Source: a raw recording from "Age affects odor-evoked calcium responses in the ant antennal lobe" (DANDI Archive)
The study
The authors image calcium in the antennal lobe of living clonal raider ants (Ooceraea biroi) and ask whether odour coding differs between young, nurse-like workers (about two weeks old) and older, forager-like workers (about two months old). Ants were given five general odorants or two alarm pheromones, at 3% or 48% in paraffin oil, or the solvent.

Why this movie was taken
It is one recording of many, not chosen for what it shows: a 15-day-old worker given 3% ethanol, a general odorant, triggered from 2.4 to 7.4 s. GCaMP6s in Orco-positive olfactory sensory neurons reports calcium in their axons in the glomeruli. Right lobe; up is lateral, right is anterior (may be rotated or mirrored). Two-photon; top row, mean of 4 planes 25-70 µm deep; bottom row, mean of 4 planes 85-130 µm deep, with separate contrast. Left, fluorescence; right, dF/F against the first 3 volumes (dark grey no change, brighter a rise, black a fall). 40 frames, 1.21 s apart, 0 to 47.18 s; 0.385 µm per pixel. Only 8 of 33 planes are used, so other glomeruli are missed. Planes are aligned in x and y only; depth shifts can cause flicker or mottling, and bleaching can cause slow dimming.

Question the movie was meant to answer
Does calcium in the glomeruli change around the odour pulse, and if so where, when and for how long?

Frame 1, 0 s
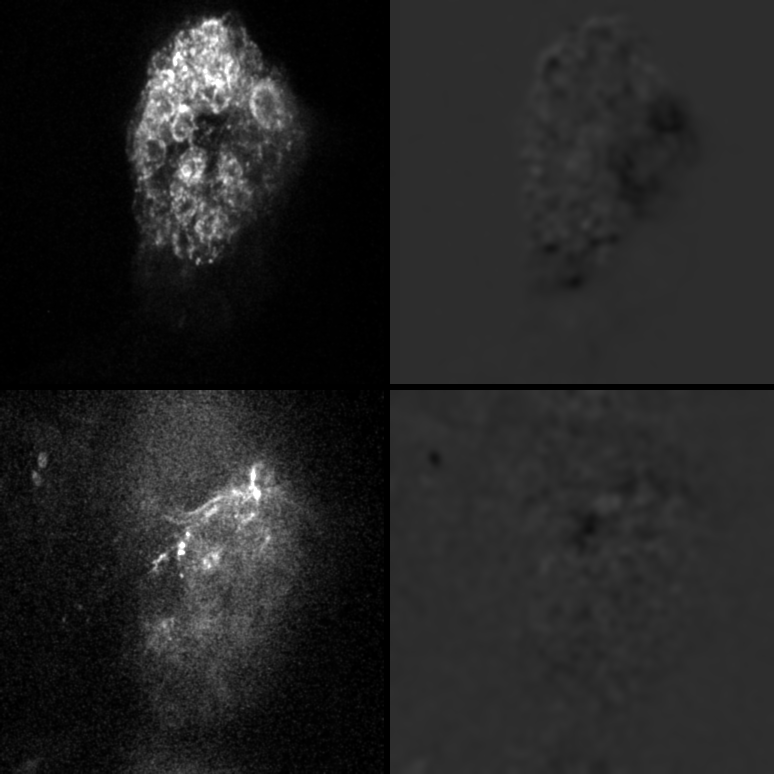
The antennal lobe is at rest, waiting for odour: this frame precedes the pulse by about 2.4 s. Olfactory sensory neurons in the antenna send their axons here. From work in insects generally, each neuron expresses mainly one odorant receptor alongside the co-receptor Orco, and axons sharing a receptor converge on a glomerulus, where they synapse onto projection neurons and local interneurons. Clonal raider ants have roughly 500 glomeruli. Odour binding opens receptor-Orco channels, spikes reach the terminals, and calcium enters to drive transmitter release. GCaMP6s reports that presynaptic calcium, so the experiment asks which glomeruli 3% ethanol recruits, and for how long.

In the shallow planes, sensory terminals pack the lobe with small glomeruli, many with bright rims and dimmer cores, as expected where sensory axons end mainly in the glomerular cortex; one large glomerulus lies at the anterolateral edge. In the deeper planes, bright strands are probably axon bundles running among sparser glomeruli. This brightness mixes resting calcium with indicator and axon density, so it does not itself mean activity. The dF/F is nearly flat, with no glomerulus-shaped rise. The dark patches on the anterior side mean slightly lower signal than in the following baseline volumes, possibly a small depth shift.

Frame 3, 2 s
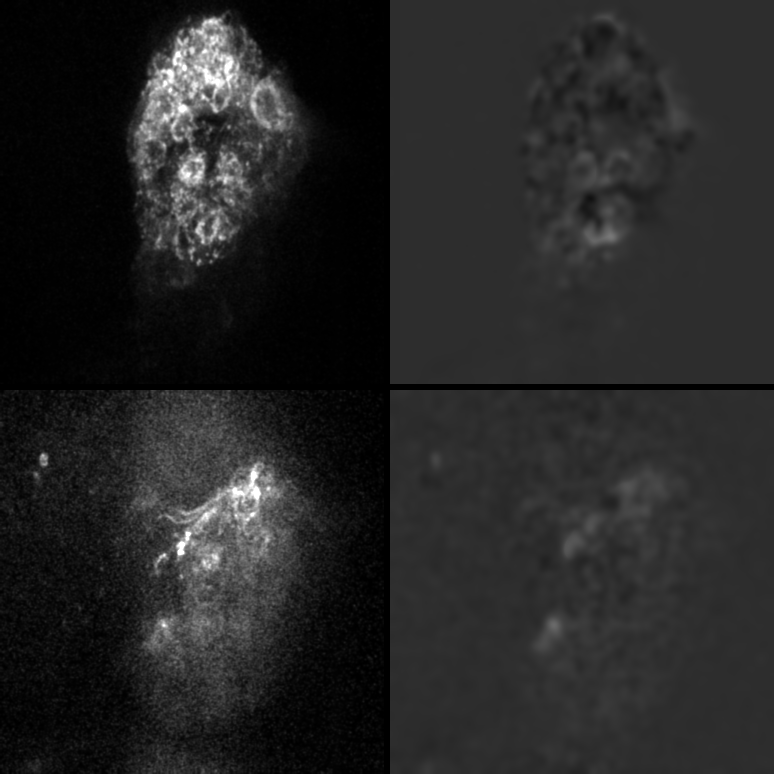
The lobe has probably not yet responded to odour; its tissue seems to have shifted in depth within the living head. This volume falls at about 2.4 s, right at the trigger, when vapour would still have to reach the antenna, open receptor-Orco channels and build up enough presynaptic calcium for GCaMP6s to report.

The medial shallow glomeruli fall below baseline at 1 s and then rise along their rims, but dark and bright patches sit side by side within one glomerulus. A sensory volley should instead raise calcium throughout the terminals of one receptor class. In the deeper planes, the axon strands change course and a ring-shaped glomerulus emerges beside the anterior bundle, as if neighbouring tissue had entered the section. Gut or muscle movement could cause this.

All three volumes so far form the baseline, so opposite deviations are partly built in. They show how large a change motion alone can produce; a true response should exceed this and persist.

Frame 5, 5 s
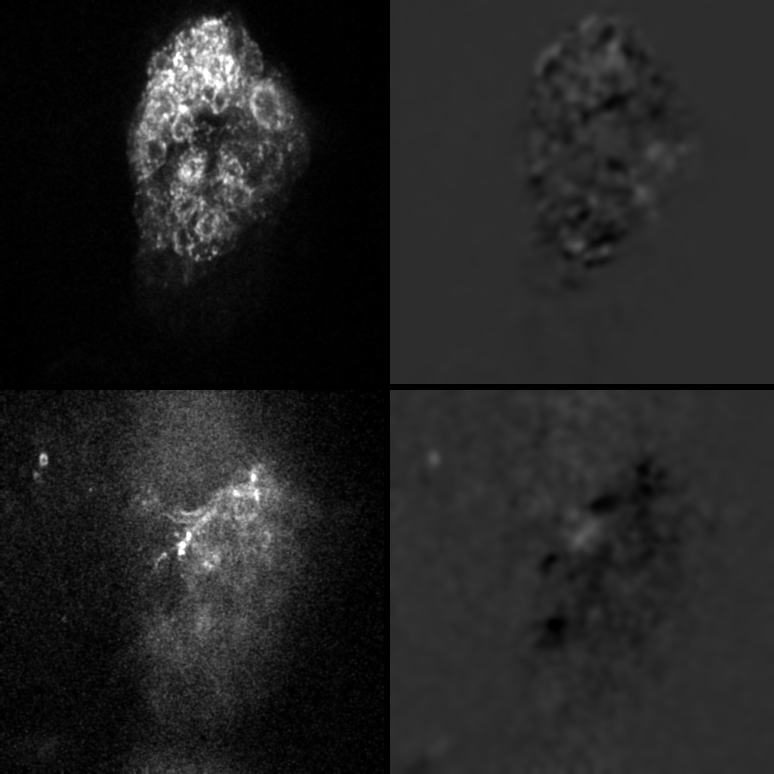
The odour valve has now been open for about 2.4 s, yet no glomerulus shows a clear sensory response; the lobe appears to have shifted in depth again. About 1.2 s into the pulse, the terminals looked much as they did at its start. The change came within the next volume: the deep posteromedial glomerulus almost vanished, the ring beside the anterior bundle faded, and the axon strands dimmed in some stretches while a patch between them brightened. The medial shallow glomerulus also dropped, from 18% above baseline to 12% below.

GABAergic interneurons can suppress sensory terminals in flies (PMC4994068), but lower presynaptic calcium would probably dim a glomerulus in place, without also altering the path of neighbouring axons. Tissue leaving the section explains both better.

In the shallow planes, two small, dim glomeruli along the anterior margin become more distinct and rise by about a quarter to a third. Their timing would suit an ethanol response, but their outlines change in the same volume, and one of them had risen by about a fifth at 1 s, before the valve opened. They are only candidates. Persistence through the pulse, then decay after it, would strengthen the case.

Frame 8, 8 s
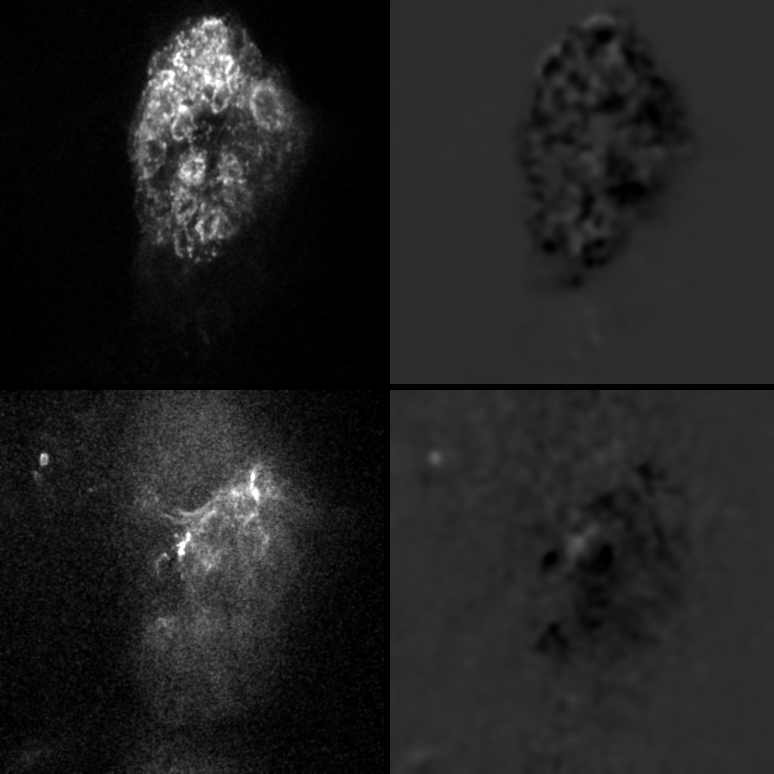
The antennal lobe has passed through the rest of the pulse without a convincing odour response, although one small anterior-margin glomerulus stays a candidate. It holds about 30% above baseline at 5, 6 and 7 s, then is within a few per cent of baseline at 8 s, about 1 s after the valve closed. That is roughly what a weak sensory response would do. Its neighbour fails the persistence test: it swings from a quarter above baseline at 5 s to below it at 6 s, above at 7 s and far below at 8 s.

The deep posteromedial glomerulus alternates in the opposite sense to that neighbour, faintly returning at 6 and 8 s and nearly vanishing at 7 s, while the nearby axon strands change shape. One back-and-forth movement in depth explains these swings in both layers. It may also explain the steadier candidate, which appeared as its surroundings changed outline and fell as the whole shallow lobe dropped to about 9% below baseline.

The fall is therefore poor evidence for odour offset, and the patchy darkening does not establish inhibition. At 3%, ethanol may recruit few or no sensory neurons sampled here; a weak response could be hidden by motion, or lie in unsampled glomeruli.

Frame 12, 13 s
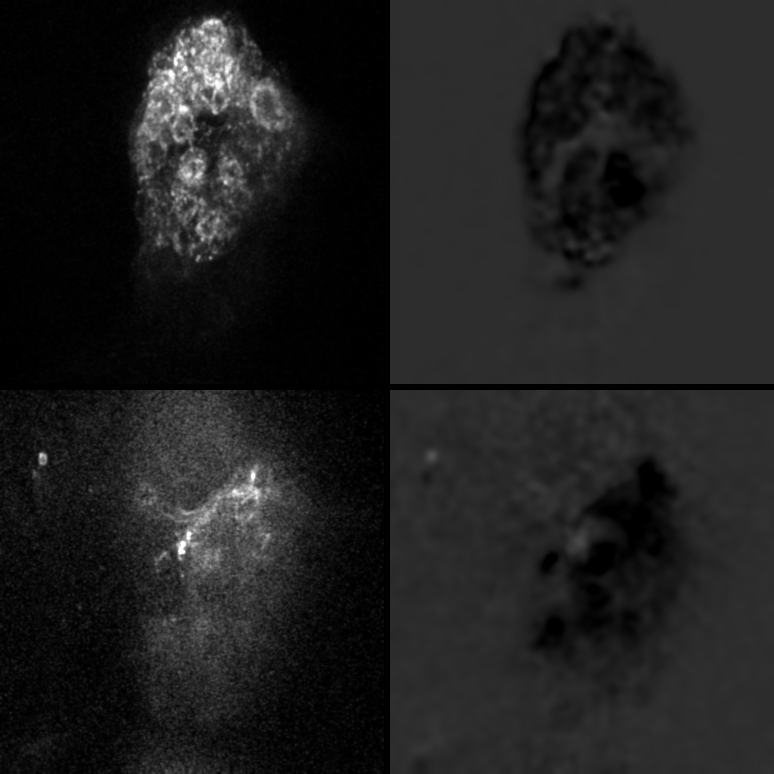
The antennal lobe still shows no convincing odour response 6 s after the valve closed, and its tissue continues to shift in depth. The steadier anterior-margin candidate now loses its case: it jumps back to about 37% above baseline at 10 s, more than 2 s after the valve closed, and is gone one volume later. Medial shallow glomeruli also rise at 10 s, a possible delayed response, but fall again by 11 s. GCaMP6s in sensory terminals would normally decay more slowly, and the deep axon bundle dims in that same volume, so motion fits better.

The whole shallow lobe fades, from about 5% below baseline at 10 s to 16% below at 13 s, as bleaching or a slow depth drift would do. One anteromedial glomerulus falls further: already dark at 8 s, it returns near baseline at 10 s, then reaches about 25% below by 13 s. Its compact shape would suit presynaptic inhibition or reduced receptor drive, but its quick recovery and relapse, and the lobe-wide share of the fall, weaken both readings. Meanwhile the deep posteromedial glomerulus reappears at 12 s and fades again at 13 s, as the deep planes darken along the bundle.

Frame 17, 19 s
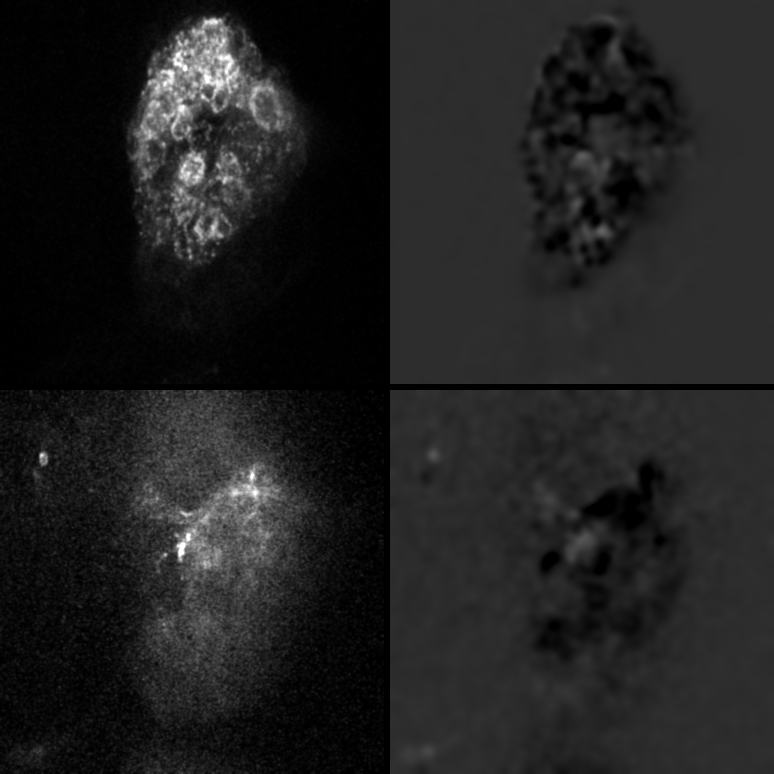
The antennal lobe stays without a recognisable ethanol response up to about 12 s after the valve closed, and movement still dominates the signal from its sensory terminals. The anteromedial shallow glomerulus, the best candidate for a lasting fall, is about 28% below baseline at 15 s, 15% at 16 s, 19% at 17 s, 11% at 18 s and 20% at 19 s. It never regains baseline, yet at 16 and 18 s it is no darker than the lobe around it, which sits 12 to 17% low. Presynaptic inhibition confined to this glomerulus would have to switch on and off every second or so; a glomerulus slipping in and out of the section is simpler.

At 19 s the central ring-shaped glomerulus rises just above baseline and some medial ones recover almost to theirs, but neighbouring spots go dark, and nothing precedes the rise. Spontaneous firing is possible, though one volume cannot show it.

The deep terminals hold a steadier pattern: the posteromedial region and the anterior axon bundle stay low, while a patch between the strands stays near or slightly above baseline beside a dark spot. This pairing suggests displaced tissue rather than sustained calcium entry, so the lobe probably rocks around a shifted resting depth.

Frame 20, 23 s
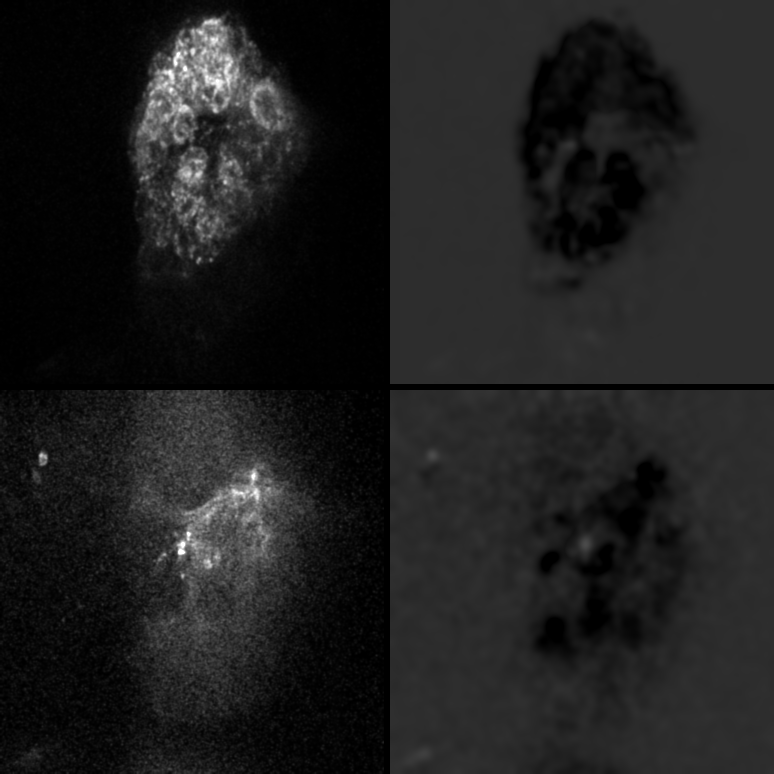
The antennal lobe appears to have made another excursion in depth rather than answered the odour, about 16 s after the valve closed. At 21 s the sensory terminals keep the 19 s pattern almost unchanged, so the rise in the central ring-shaped glomerulus lasted two volumes; its dark neighbours persisted too, as a brief pause in motion would allow. At 22 s that rise disappears and the shallow lobe drops within one volume from about 14% to 21% below baseline. By 23 s the central glomerulus is about 20% below baseline and has changed from a compact ring to a longer, divided outline, much as it looked at 13 s, while the medial glomeruli look rearranged.

Lobe-wide presynaptic inhibition could lower calcium broadly, but should not redraw glomerular borders, and bleaching would be more gradual. The return of an earlier outline suggests a depth the lobe had visited before. In the deeper planes, a faint anterior ring returns at 22 s and fades at 23 s, and the axons' posterior branch dims from 22 s, supporting displacement. Any small calcium change beneath this remains unresolved.

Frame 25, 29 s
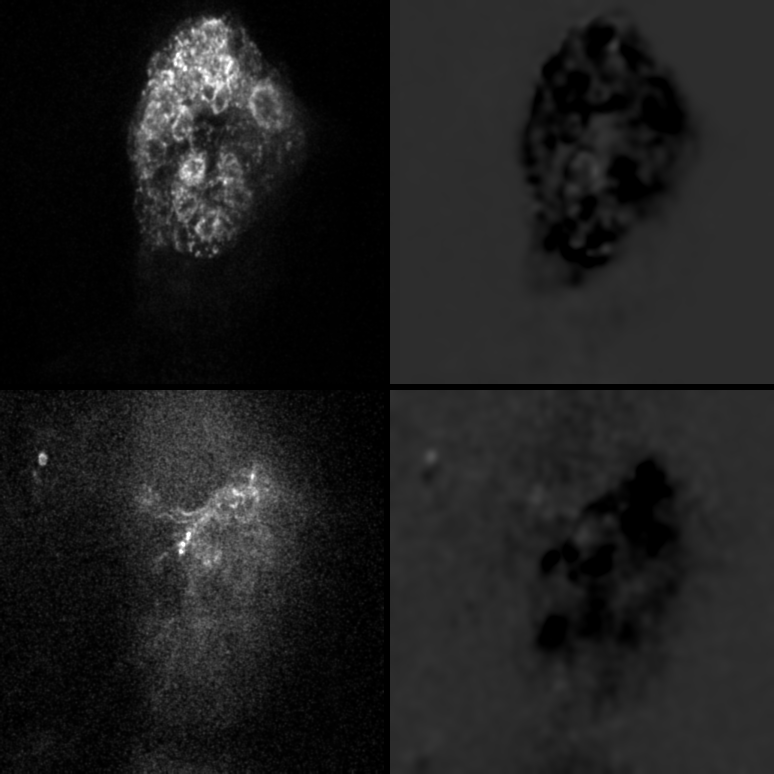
The antennal lobe still shows no recognisable odour response about 22 s after the valve closed, and its tissue has probably moved again, into a position it then holds more steadily. The central glomerulus regains its compact ring by 25 s and stays only 3 to 8% below baseline through 29 s, although the shallow lobe as a whole sits 18 to 20% low. A medial ring also becomes clearer. The large anterolateral glomerulus, which had already been dim since about 8 s, sinks a little further to about a quarter below baseline by 27 to 29 s.

The anteromedial shallow glomerulus stays low throughout, longer than in its earlier flicker, but only slightly lower than the lobe around it. Sustained presynaptic inhibition could do this, but the deep anterior axon bundle darkens again too, from 24 s, and its posterior branches change visibility, which favours displacement. Bleaching may account for much of the widespread fall, yet cannot alone explain the central ring's recovery. This steadiness therefore cannot be read as lasting calcium suppression in the sensory terminals.

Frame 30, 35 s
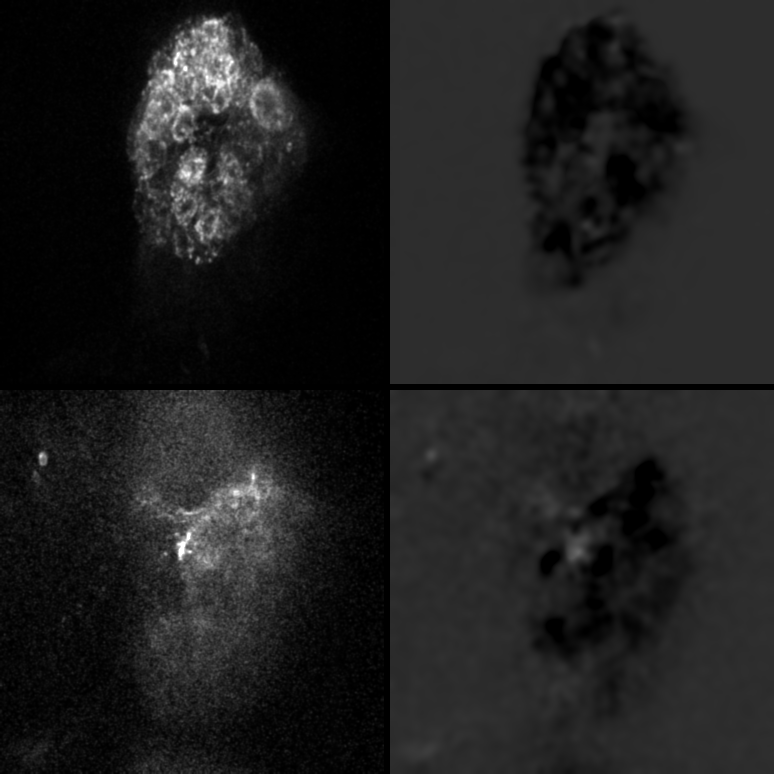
About 28 s after the valve closed, the antennal lobe is again moving in depth rather than showing a recognisable odour response; the steadier position described at 29 s lasted only about another volume. The anteromedial shallow glomerulus lifts at 31 s to about 10% below baseline as two anterior-margin glomeruli rise 10 to 20% above it, then darkens again from 33 s. These are the same small glomeruli that brightened around the pulse, and here they do so 24 s after the odour ended. Lasting presynaptic inhibition should not lift for a single volume.

At 33 s the deep anterior axon bundle partly recovers, to about 14% below baseline, and at 34 s it falls to 28% below as many shallow glomeruli drop with it. Such a reversible loss weakens bleaching as the main cause of these swings, and a fall shared by axons and terminals at both depths suits displacement.

By 35 s the deep patch between the strands brightens beside dark spots, while the medial end of the bundle changes from beads to a continuous segment. Calcium could brighten these axons, but the altered outline suggests that a different stretch entered the section.

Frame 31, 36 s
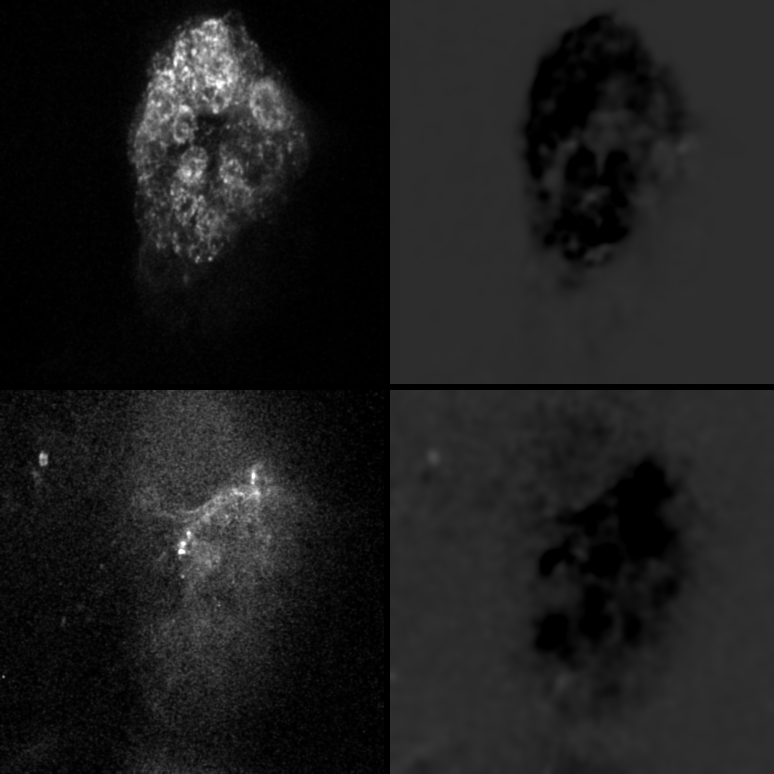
About 29 s after the valve closed, the antennal lobe has probably made another depth excursion, and its sensory terminals still give no recognisable odour response. The deep patch between the strands, bright at 35 s, has lost its rise one volume later, and the medial end of the axon bundle has gone from a continuous segment back to beads. A calcium rise carried by GCaMP6s would more likely leave a decaying tail and would not reshape the axons, so this supports the displacement reading.

The deep anterior region meanwhile falls much more broadly below baseline. In the shallow planes the central glomerulus drops and the medial rings lose their clear outlines, yet the large anterolateral glomerulus moves back toward baseline and the small anterior-margin ones recover almost to it. Lobe-wide inhibition or bleaching should not spare them. Selective presynaptic inhibition could produce mixed changes, but would not erase glomerular borders; a tilt as well as a depth shift might explain the uneven pattern. The shallow outlines now resemble those at 1 s, before the valve opened, so the lobe has probably returned to a depth it had visited without odour.

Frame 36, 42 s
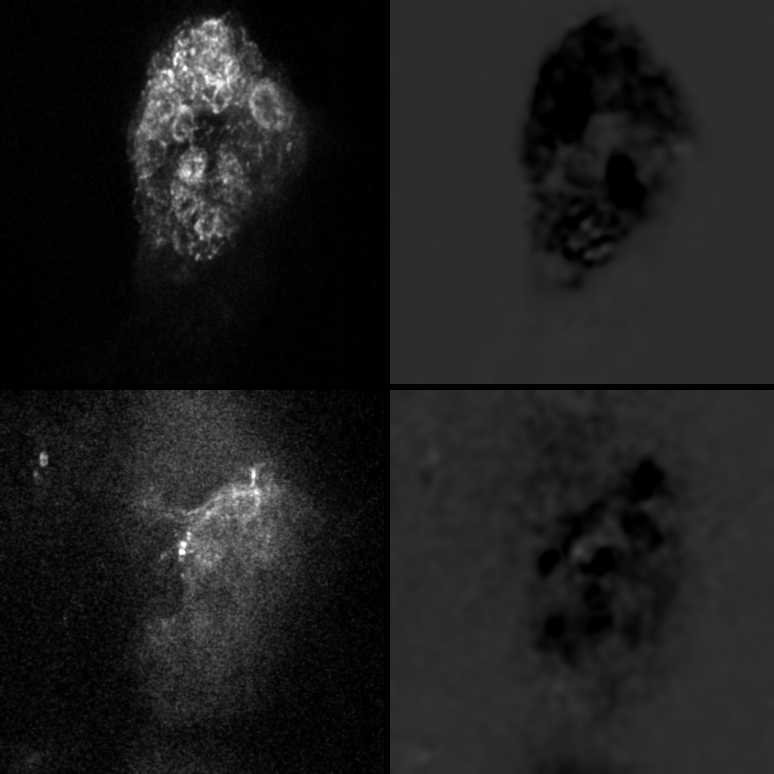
About 35 s after the valve closed, the antennal lobe is probably still rocking between depths, and its sensory terminals show no recognisable odour response. The central shallow glomerulus alternates volume by volume, about 10 to 14% below baseline at 38, 40 and 42 s and 29 to 33% below at 39 and 41 s. At 39 s the whole lobe darkens with it, at both depths, to 28% below baseline in the shallow planes, the lowest yet. At 41 s the anterior margin instead moves the opposite way, brightening as the central glomerulus darkens, as it did at 36 s; at 42 s both reverse, and a medial ring regains its outline. GCaMP6s should smooth true calcium swings this fast, so the seesaw supports tilt or displacement. Because the alternation nearly matches the sampling limit, the real movement could be faster, but its source is not visible.

The deep axons brighten clearly at the medial end of their bundle at 38 s only. At 42 s the anterior bundle rises from about 30% to 20% below baseline, so roughly a third of its deficit is reversible and probably movement. The rest could be bleaching: another recording from this same ant, with steadier outlines, loses nearly a fifth of its shallow signal.

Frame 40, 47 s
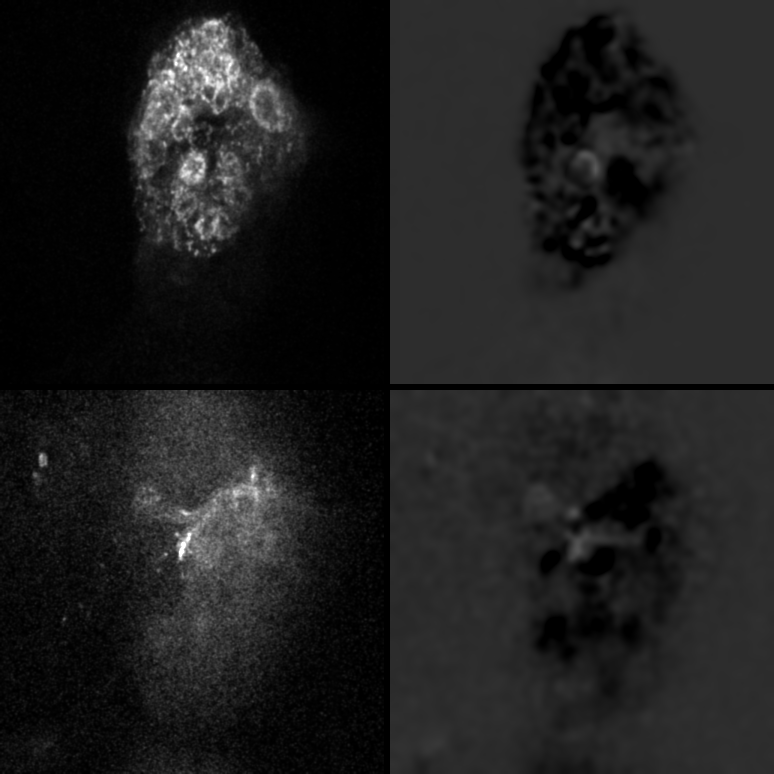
The recording ends about 40 s after the valve closed, with the antennal lobe still moving and no identifiable ethanol response in the sampled sensory terminals. The seesaw recurs at 45 s, when the central shallow glomerulus darkens as spots along the anterior margin brighten. The anterior spots fall back within one volume, while the central glomerulus stays low at 46 s, so the two regions are not locked together and simple rocking about one axis may not be enough. At 47 s the central glomerulus rises along its rim, up to about 19% above baseline, while the lobe as a whole remains 20% below. In the same volume, the deep patch between the strands brightens and the medial end of the axon bundle changes from beads to a continuous segment, as at 35 and 38 s; the shallow outlines most resemble those at 38 s, so the lobe has probably revisited a similar depth. Spontaneous firing could add to that one glomerulus, but no later volume can test for decay.

The anteromedial glomerulus stays about 30% below baseline, more than the lobe-wide fall, which displacement together with bleaching could explain. For these planes, then, the answer is no detectable response, not proof that ethanol recruits no neurons.

